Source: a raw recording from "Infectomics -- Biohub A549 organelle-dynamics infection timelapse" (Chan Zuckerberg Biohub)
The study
A collection of live A549 human lung adenocarcinoma cells carrying fluorescent reporters, filmed with and without flavivirus on Mantis, a label-free and light-sheet microscope, to follow organelle dynamics during infection. For this marker there are six Zika fields (well C2) and six uninfected fields (well C1).

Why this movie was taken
It is one of the Zika fields (MOI 5), not chosen for what it shows, and may be uneventful. Top panel: fluorescence; green = G3BP1, a cytosolic protein that can gather in stress granules; magenta = mCherry viral infection sensor. From general knowledge, not the record, such sensors are anchored in the endoplasmic reticulum and move into the nucleus once cut by the viral protease. Bottom panel: label-free phase of the same field, one plane. 66 frames, 10 min apart, from 3 h to 13.83 h after infection (taking the archive's time as the first frame); 0.187 µm per pixel, about 170 µm across. Virus was added before filming. Fluorescence is a projection that may miss part of the cells' depth, with gamma 0.7 and fixed contrast; bright parts can saturate. Bleaching, drift and focus are uncorrected. Fields of one well can overlap.

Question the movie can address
Do the distributions of G3BP1 and the sensor, and the cells' shape, change over these hours, in which cells and when, or do they stay the same?

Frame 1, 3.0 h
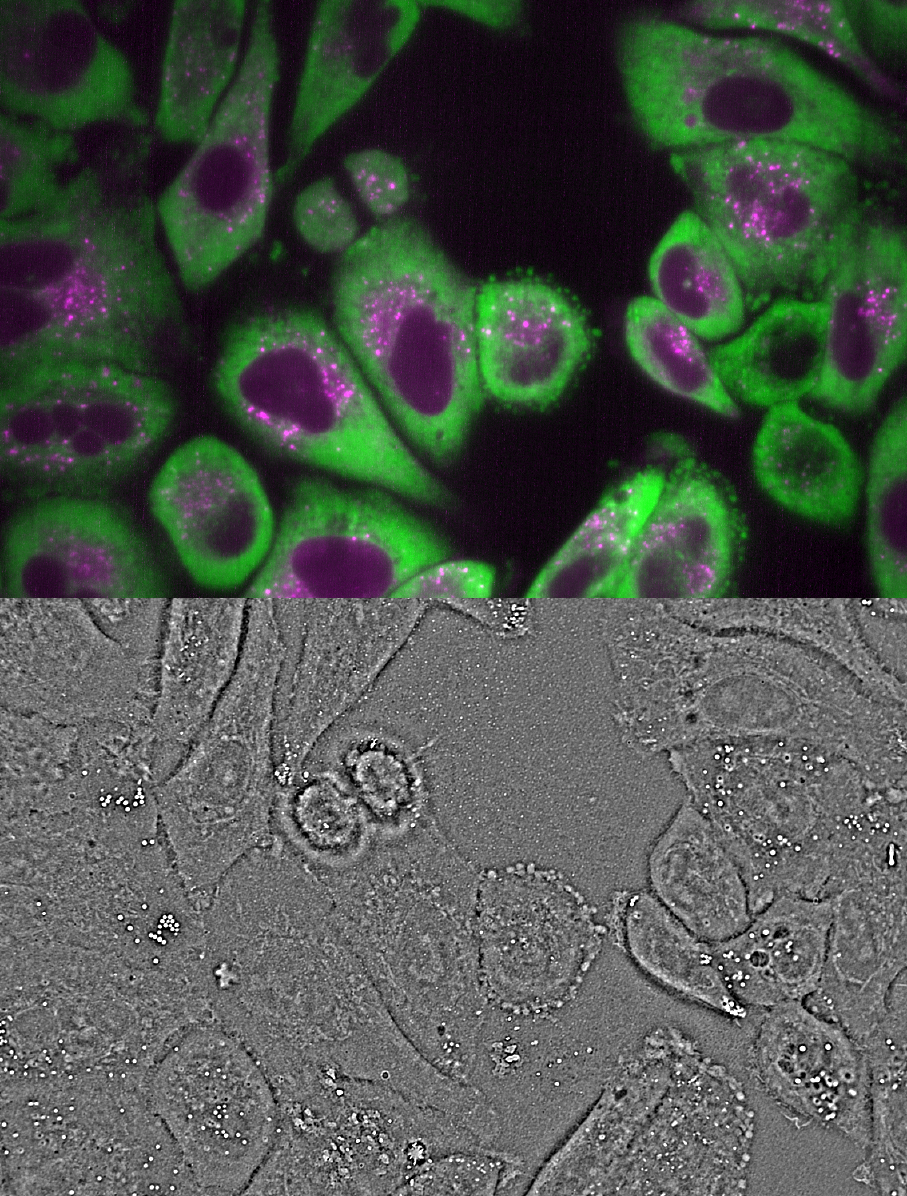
These A549 lung epithelial cells have been exposed to Zika virus for about three hours, and nothing visible yet separates infected from uninfected cells. In other work, the virus enters by endocytosis and its genome is translated at the ER, where the viral protease NS2B-NS3 cuts the polyprotein; a sensor cut by that protease should release mCherry into the nucleus. G3BP1 binds RNA and, when translation initiation stalls, condenses with untranslated mRNA into stress granules, a response flaviviruses often suppress. The movie can therefore follow both protease activity and the host's stress response.

G3BP1 is now spread through the cytosol and kept out of nuclei, with no convincing stress granules, so most cells are probably still translating. The sensor sits in perinuclear puncta, perhaps lysosomes holding degradation-resistant mCherry rather than intact ER. Nuclei already carry a weak, even sensor signal, a baseline against which any later rise must be judged.

The cells differ in condition. Most are spread, but one central cell and another at the lower edge are fringed with small G3BP1-containing blebs, where cytosol pushes out the membrane. The adjoining pair of small round cells could be recent daughters reattaching, or cells detaching. Cells at the right hold large vacuoles or droplets. With infection this young, these differences need not be viral.

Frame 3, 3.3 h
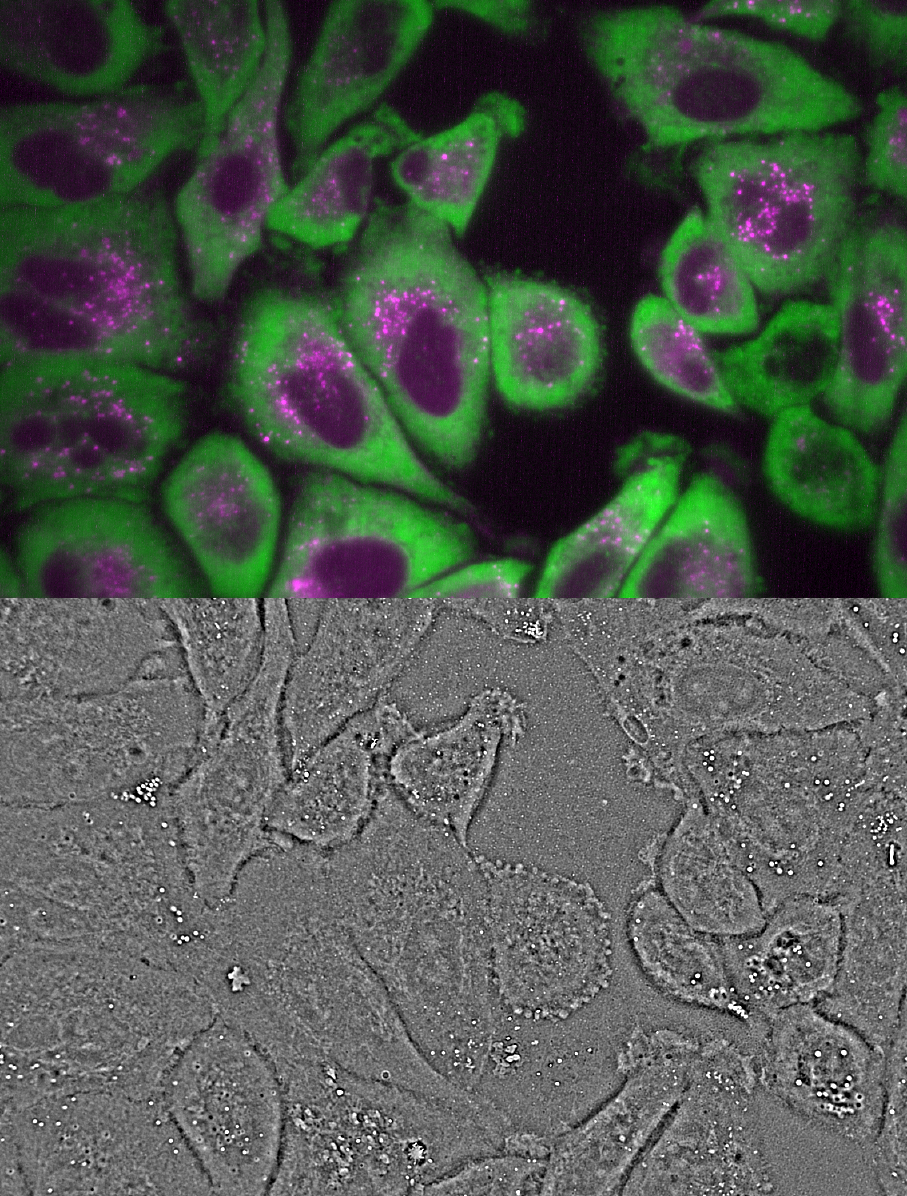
The pair of small round cells is respreading on the substrate, which favours recent daughters finishing division rather than cells detaching, although two neighbours reattaching would spread in the same way. Within ten minutes both flatten and elongate, and by 3.3 h they are angular, with ruffled protrusions. The daughter facing the gap pushes its ruffle into open space, probably by branched actin assembly as integrin adhesions re-form. G3BP1 now leaves clear nuclear areas in both, as expected once nuclear envelopes have closed; when they were round, height may have hidden this.

The blebbing cells are not dying. The lower-edge cell loses most of its fringe while its neighbour extends a ruffled lamella, and the central cell keeps a beaded margin in phase but shows fewer G3BP1-filled blebs. This suggests reversible cortical contractility.

G3BP1 remains diffuse, and the sensor remains in perinuclear puncta without a clear nuclear rise, so neither stress granule assembly nor protease activity is evident yet.

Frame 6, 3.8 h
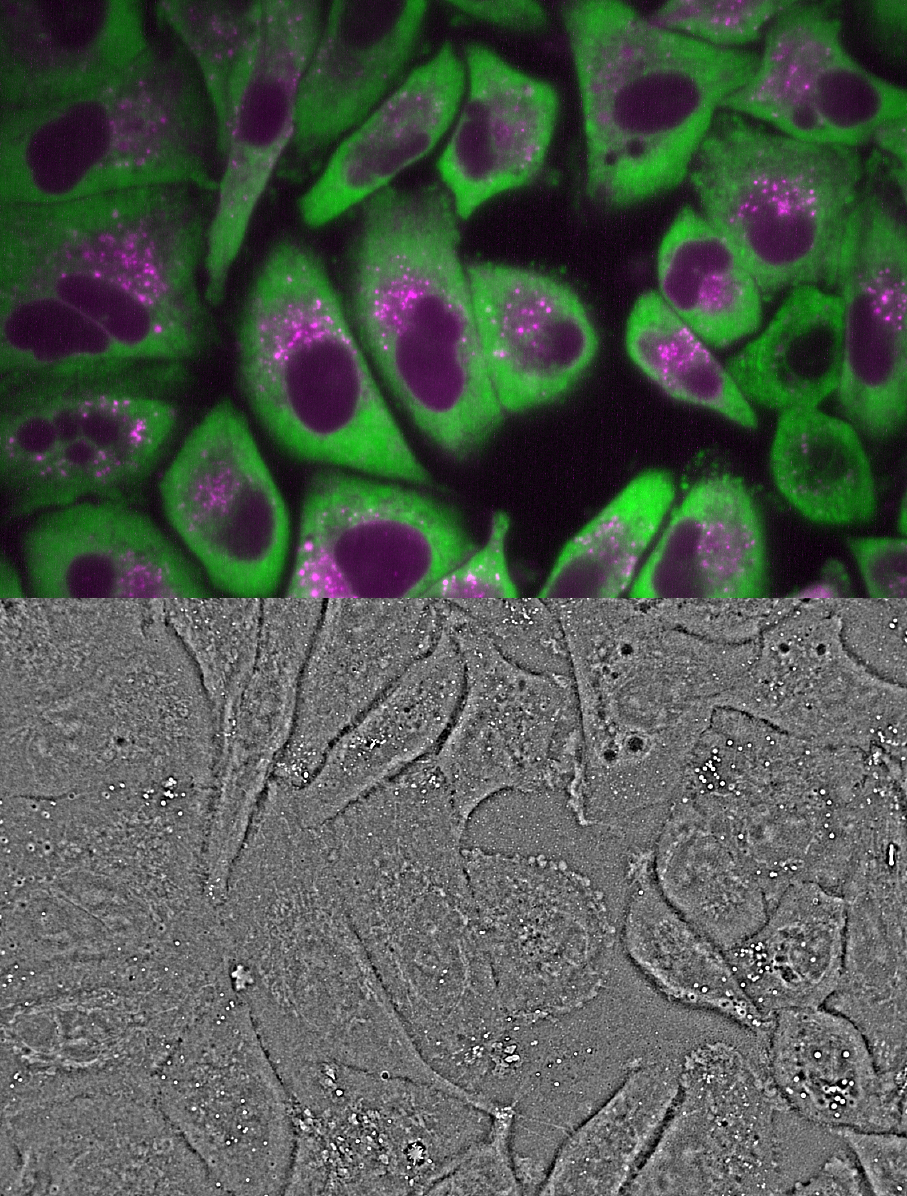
The A549 cells are still remodelling their shape and adhesions without a visible antiviral response. The central blebbing cell is flattening: its round outline widens along the contact with its left neighbour, G3BP1-filled blebs become sparser, and its nucleus emerges as a clear G3BP1-free area near the free edge, with the sensor puncta on the other side. Some of that clarity may be focus, since several nuclei sharpen together. This fits recovering adhesion, strengthening the case for reversible contractility.

The two presumed daughters lengthen by 3.5 h; one then pulls in its pointed ends and becomes polygonal, so spreading includes retraction. The large cell above the gap extends and ruffles into it, while round G3BP1-free vacuoles appear behind its front by 3.7 h. They could be macropinosomes closed from ruffles, though their formation is not resolved.

G3BP1 stays diffuse and nuclear sensor shows no convincing rise, so neither reporter yet distinguishes infected cells.

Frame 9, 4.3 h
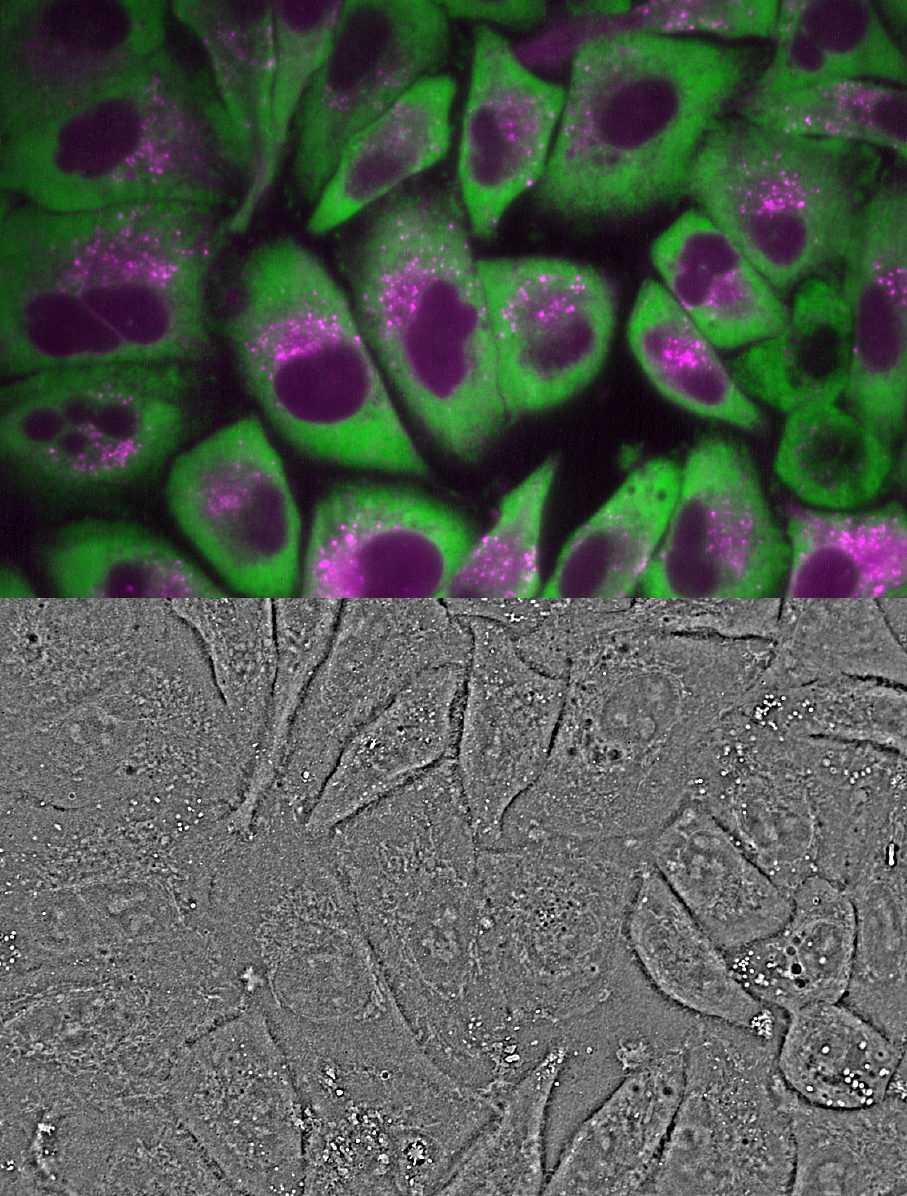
The A549 cells are closing the gap by spreading thin lamellae. The large cell above it ruffles across by 4.0 h and meets the central cell by 4.2 h, where phase shows a fine boundary although fluorescence still looks dark, probably because the lamellae hold too little cytosol for G3BP1 to show. The central cell loses its bleb fringe and broadens, completing its recovery.

The large cell's vacuoles shrink and are gone from the G3BP1 image by 4.3 h, while the lower-edge cell, after ruffling at 4.0 h, gains new G3BP1-free vacuoles behind its front. Formation after ruffling and loss within tens of minutes favour macropinosomes, though fusion is not resolved.

A cell entering at the lower right has strong cytoplasmic sensor but a darker nucleus, suggesting high expression rather than cleavage. The two droplet-laden cells have almost no sensor, so they may be unable to report protease. G3BP1 remains without stress granules.

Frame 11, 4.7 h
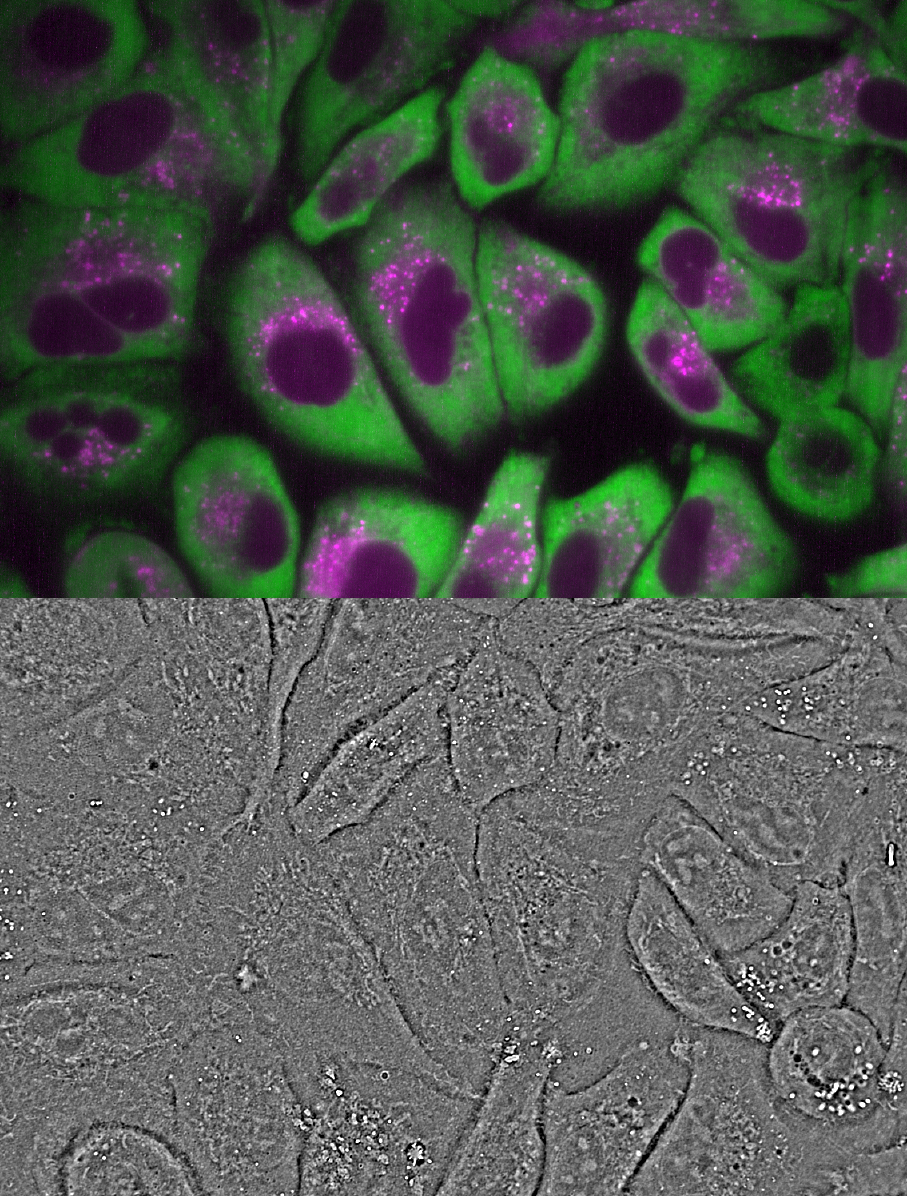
The A549 monolayer keeps remodelling, and two cells now round up. At the lower left edge, a previously spread cell has a rounded border by 4.7 h, and its clear nuclear area is replaced by diffuse G3BP1. This fits mitotic rounding with nuclear-envelope breakdown, although chromosomes are not visible and cytosol above the nucleus could hide it. The lower droplet-laden cell rounds by 4.5 h and stays round, with its droplets pushed aside. It still excludes G3BP1 from a central area, so it could be in early mitosis or losing adhesion.

The lower-edge cell blebs or ruffles at 4.5 h, then smooths as its vacuoles disappear, again favouring transient macropinosomes. The small cell above the centre pulls in its pointed end, probably by rear contraction. The daughter facing the gap shows two G3BP1-free lobes beside its sensor cluster, suggesting a folded nucleus or one partly covered by perinuclear organelles.

No stress granules assemble and nuclear sensor does not convincingly rise, so the rounding cannot be attributed to Zika.

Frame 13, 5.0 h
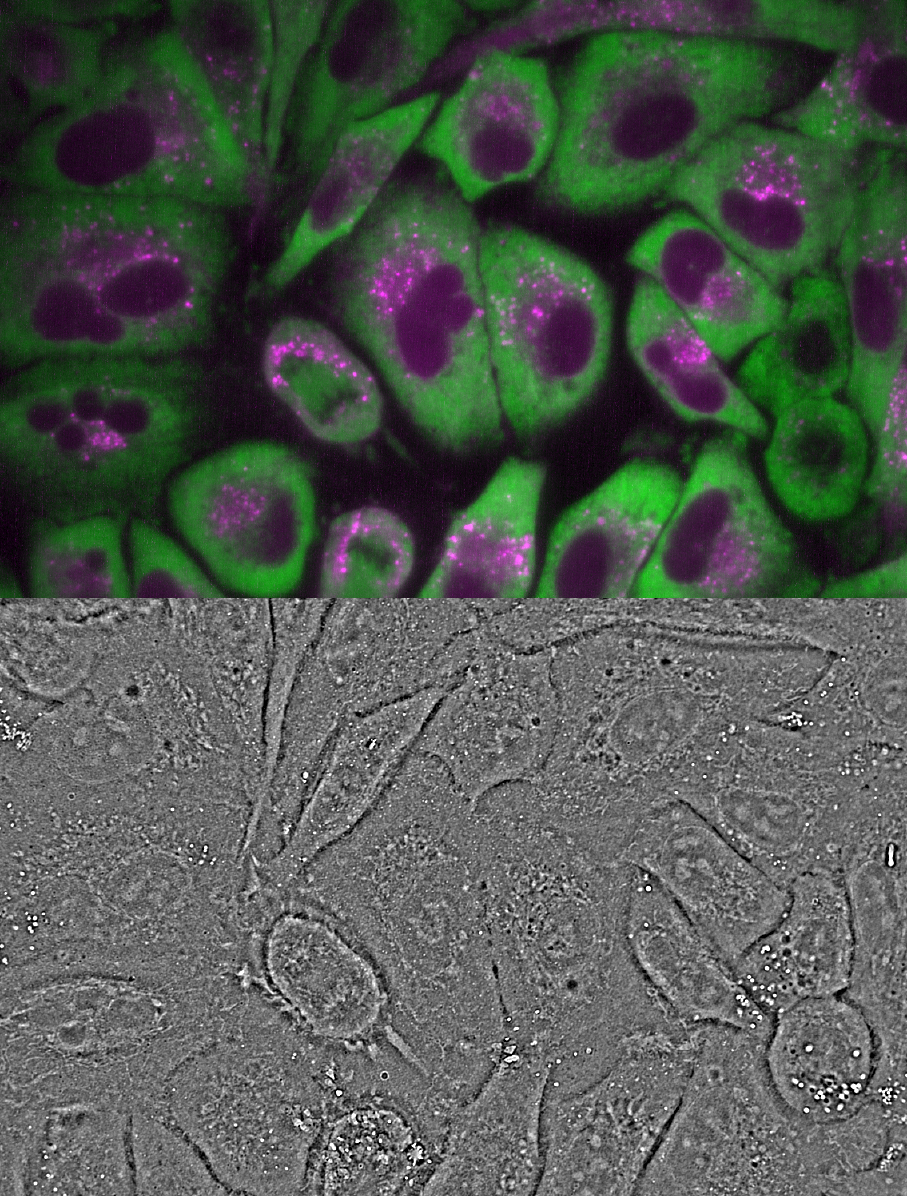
Two more A549 cells enter mitosis, and a third finishes it. The large cell left of the central pair still has an intact, G3BP1-free nucleus at 4.8 h, though rounder and with a faint texture that suggests prophase. By 5.0 h it is a compact oval tethered by retraction fibres. G3BP1 fills its former nuclear area except for a dark band, probably condensed chromosomes, so the envelope has broken down within about ten minutes. The large sensor-rich cell directly below it, at the lower edge, changes the same way, while the formerly vacuolated lower-edge cell stays spread with its nucleus intact.

In both, soluble G3BP1 enters the central spindle area while puncta and hazy sensor stay around it, as expected if membranes are excluded from the spindle. Some sensor is therefore probably still ER-bound.

The round lower-left cell is now two adjoining cells with G3BP1-free nuclei, confirming mitosis. The droplet-laden cell stays round with its centre still G3BP1-free, so its fate is open. The elongated cell above extends a point toward the vacated space. No stress granules or clear nuclear sensor rise appear.

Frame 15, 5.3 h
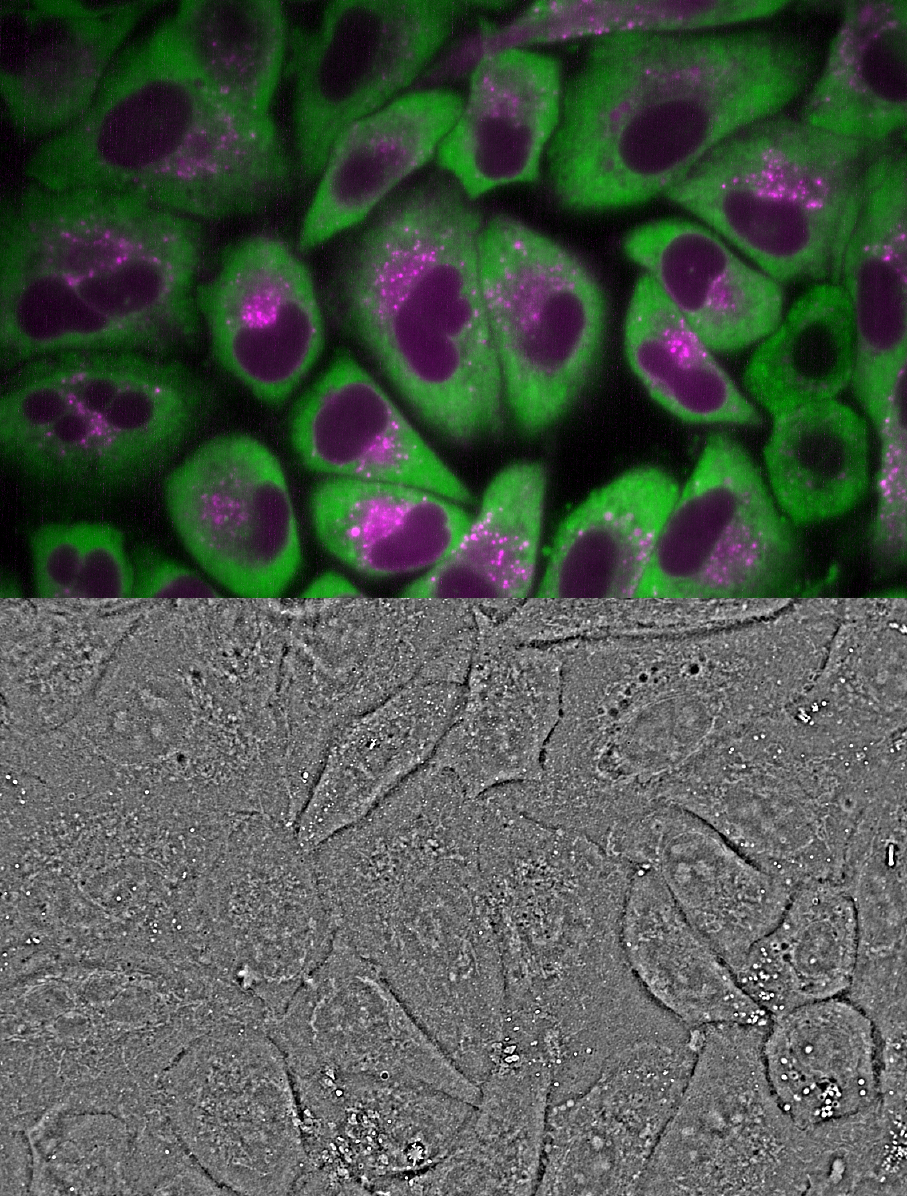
Both rounded A549 cells have exited mitosis. By 5.2 h, two daughters have most likely replaced the upper cell, and one daughter of the lower cell lies below them, its sister probably at the field edge. Their G3BP1-free nuclei show that envelopes have re-formed and G3BP1 is again excluded. Going from an open spindle to spread daughters in one interval is fast for mammalian cells, yet other fields filmed at the same time show no jump here, so a missed stretch of recording is not supported.

In the upper pair, sensor puncta cluster on the sides of the nuclei facing away from the sister, consistent with organelles inherited around spindle poles. Neither daughter nucleus is clearly enriched in mCherry.

The elongated cell withdraws its point and broadens, and a neighbouring thin process retracts by 5.3 h, probably by contraction as adhesions release. The droplet-laden cell keeps its G3BP1-free nucleus and becomes slightly angular, weakening the mitosis reading. G3BP1 remains diffuse, without stress granules.

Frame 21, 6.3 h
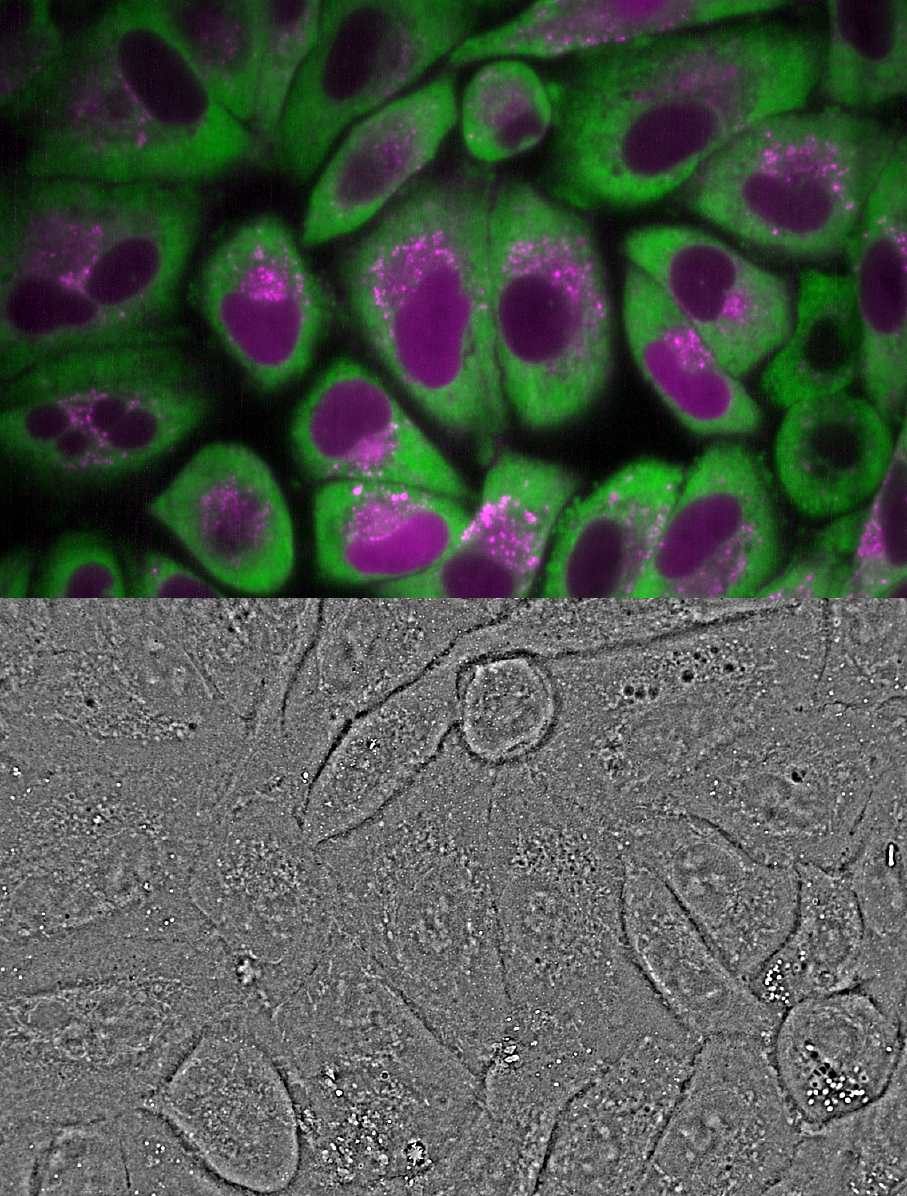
Zika protease activity is probably now being reported in several of these A549 cells, the first clear sensor response. The left cell of the central pair, the lower-edge cell, the neighbour to the pair's left and the lower of the two small sister-like cells all gain a smooth nuclear mCherry signal, obvious by about 5.8–6.0 h and strongest at 6.3 h. G3BP1 stays out of these nuclei, so envelope leakage is unlikely. Other nuclei, including the adjoining small cell's, remain dim, arguing against a global focus or exposure effect. Cells therefore reach detectable cleavage at different times, perhaps through differing viral dose, translation or sensor expression. Puncta persist, fitting a pool not readily released.

G3BP1 forms no convincing stress granules, so viral translation may be proceeding without a visible granule response. The small upper cell rounds from 5.5 h, entering mitosis or losing adhesion, while cells at the lower gap bleb. Neither behaviour tracks nuclear mCherry consistently.

